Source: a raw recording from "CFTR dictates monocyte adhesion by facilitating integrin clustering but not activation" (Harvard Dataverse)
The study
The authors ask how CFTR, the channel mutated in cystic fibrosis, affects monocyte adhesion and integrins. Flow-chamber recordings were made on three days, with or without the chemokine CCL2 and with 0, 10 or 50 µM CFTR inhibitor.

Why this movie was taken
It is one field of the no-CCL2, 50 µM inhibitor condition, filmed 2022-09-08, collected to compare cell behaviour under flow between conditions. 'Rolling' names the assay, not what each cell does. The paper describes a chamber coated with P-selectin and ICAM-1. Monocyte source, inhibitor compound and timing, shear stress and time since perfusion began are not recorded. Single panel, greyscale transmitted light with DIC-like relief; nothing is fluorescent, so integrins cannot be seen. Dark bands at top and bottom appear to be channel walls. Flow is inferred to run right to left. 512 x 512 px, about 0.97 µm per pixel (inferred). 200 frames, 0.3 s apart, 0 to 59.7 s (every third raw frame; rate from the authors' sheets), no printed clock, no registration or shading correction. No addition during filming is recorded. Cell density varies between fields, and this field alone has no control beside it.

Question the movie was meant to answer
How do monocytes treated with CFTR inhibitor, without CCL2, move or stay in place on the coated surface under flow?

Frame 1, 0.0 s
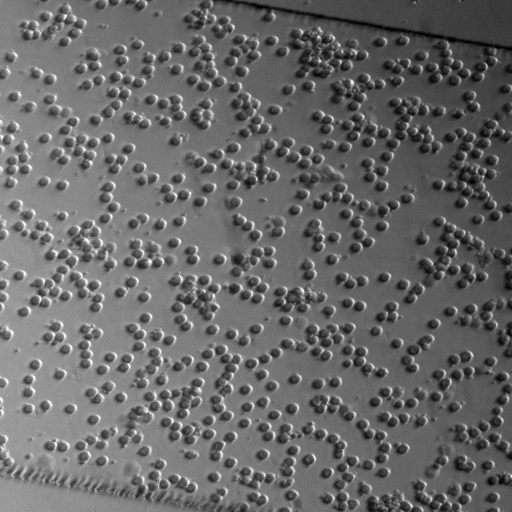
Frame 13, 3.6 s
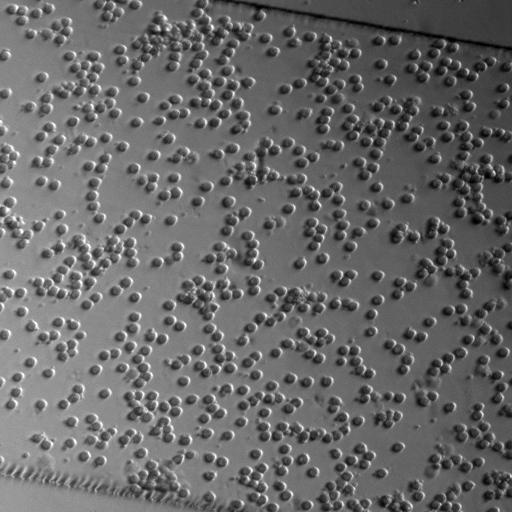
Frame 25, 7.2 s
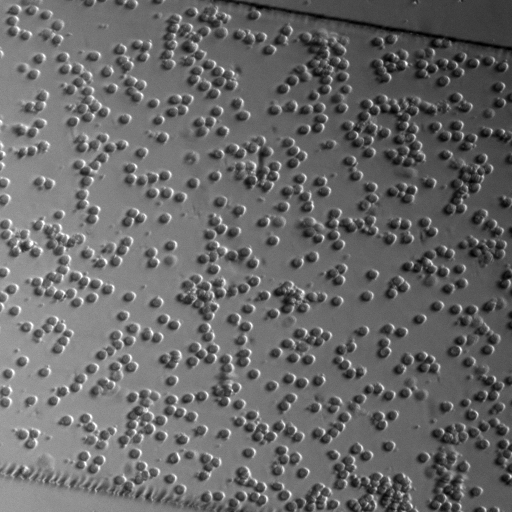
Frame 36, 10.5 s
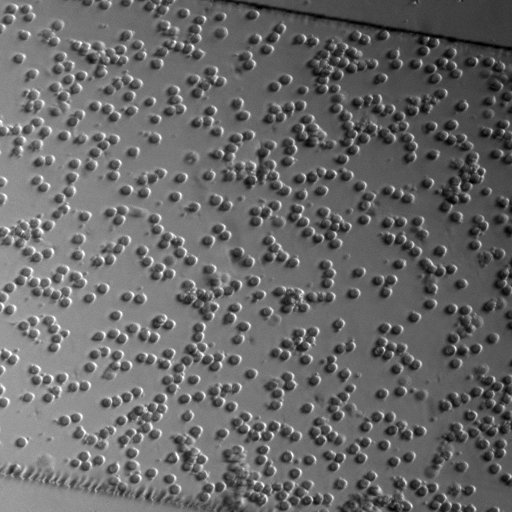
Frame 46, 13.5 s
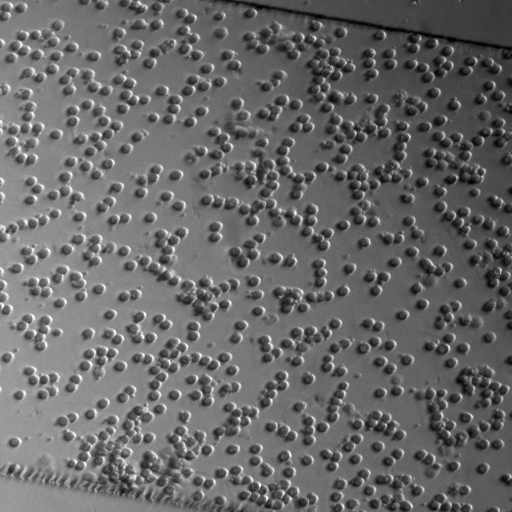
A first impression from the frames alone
A pale, ghost-like body creeps in steps at about the speed of the intact monocytes. Seen: a round body with very little relief lies below the upstream clump at 0 s. It can be followed through the close-ups (3.6, 8.4, 13.5, 19.5, 25.2, 31.2, 40.8, 47.7 s) until it is beside the downstream clump near 50 s. By eye it covers roughly 80 µm, or about 1.5 µm/s on average, with slow stretches (about 11-18 s) and faster ones. This refines the summary, which says only that pale bodies stayed put. Known: fixed leukocytes and ligand-coated beads can roll on selectins, so selectin rolling does not need a living cell. Inference: this may be a lysed or flattened cell still carrying PSGL-1, a different cell type, or a cell slightly out of focus. If it is a ghost, the common creep is largely passive, set by surface bonds and drag, and creeping speed alone would say little about CFTR-dependent signalling. Identity across the sampled frames is likely but was not tracked frame by frame.

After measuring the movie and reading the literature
A ghost-like pale cell rolls like its neighbours
In one of six flow-chamber movies a single faint round body, possibly a dead or emptied cell though nothing in the movie tests that, creeps along the adhesive surface for 50 seconds within the range of speed and unevenness of the normal-looking monocytes around it.

What the movie cannot test comes first: there is no viability dye, no PSGL-1 label, no block of the bonds and one focal plane. So whether the pale body is dead, and what holds it, is inference.

The motion is real. Tracked from 0 to 50.7 s it is a single body, not several. It travels 79.5 um downstream at a mean 1.57 um/s, slowing to 1.08 um/s at about 11-18 s. No full stop was resolved, but held bodies tracked the same way show enough noise that short stops could hide.

The motion is also ordinary. Of 834 moving round cells 319 are slower, and 13 of 19 in its own lane are slower. Its unevenness lies within the cells' range: over the full track 27 of 40 cells measured with the same tracker are steadier, while in matched shorter windows only 9 of 40 are. After pausing at the downstream clump it vanishes, and within a second a like body appears 32 um downstream and creeps on. Intact cells are known to detach and reattach in this way, but identity across the gap is inferred.

The body has under half the relief of its neighbours, with a rim almost as narrow as theirs, which argues against a live cell out of focus. A cell that has lost much of its content fits best, at about 55%; another cell type remains possible.

In this field at least three more pale bodies creep for 5-11 s, and others stay put. The first-stage summary that pale bodies stay put is therefore incomplete. In five other movies none was found, although the same search recovered 72 of 75 planted copies. The pale roller is thus a feature of one movie in six, absent from three further fields at the same inhibitor dose. Uninhibited round cells roll at much the same speed (median 1.61 um/s). Nothing links it to CFTR.

The first reader's wider inference, that common creep is largely passive, is not shown here by one body. It is already a standard view: rolling is called passive in print, and fixed cells and ligand-coated beads roll, though less stably than live cells (PMC8280113). What is left as new is small: one seemingly emptied body rolled within the live range of unevenness. That is a lead and a caution that dead or emptied cells may be counted as rollers. The record mentions no such bodies, but the paper's text was unavailable. A viability dye, PSGL-1 blockade and fixed-cell controls would settle it.

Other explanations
1. Intact cell of another kind or of low refractive index, rolling normally: about 28%. For: purity unknown; internal dark patches at f8-60 and f85-118, though fixed specks explain some. Against: relief under half of neighbours'.
2. Ordinary live cell out of focus: about 8%. Against: rim width 3.0 v 2.75 px. No focus series.
3. Pushed by colliding cells rather than bonds: about 8%. Against: creeps while largely isolated at f86-118.
4. Several bodies stitched: about 1% for f1-170; about 15-20% for the link across f174-177, a separate question.
5. Optical artefact, drift or stage motion: under 1%; a held pale body moved 0.02 um net in f97-199.
Could data handling make it? No projection or averaging is involved; frames are every third raw frame at fixed contrast. Excerpting hides motion between 0.3-s frames, which matters for the hop and for short stops, not for the 50-s path. Tracking smooths jitter; the same tracker was applied to 40 cells.

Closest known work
Nearest opened: PMC8280113, which states from earlier work that live cells roll more stably on selectin than fixed cells or ligand-coated microspheres. Same: non-living carriers roll. Differs: fixed cells and beads, not a spontaneously pale body among live cells. Left as new: only that one seemingly emptied body rolled within the live range of unevenness. Its reference list has Goetz 1997 (isolated PSGL-1 dynamic adhesion to P- and E-selectin), not opened.
PMC5349612 (opened): calls selectin rolling passive and shows transient detachment and reattachment in HL-60 cells on P-selectin. Differs: intact cells.
PMC4928115 (abstract only): tether breaking gives microjumps in rolling neutrophils. Differs: intact cells, high shear.
No paper on spontaneously emptied leukocytes rolling among live ones was found; open papers only, and the classic fixed-cell work was not reached.

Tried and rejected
Global-template tracking lost the body when bright cells passed. First pale-body search returned no output, rerun at half frame rate. A looser search could not tell pale from ordinary cells and was discarded. My earlier claim that it rolls 'no less steadily' was dropped after the same-tracker test, and 'sensitivity unproven' after the planted-body test. Two other stationary controls showed 1.2-1.4 um apparent drift and 3-s noise SD 0.16 and 0.41 um/s as cells passed. Rotation could not be decided: fixed specks near (263-267,317) mimic internal marks.

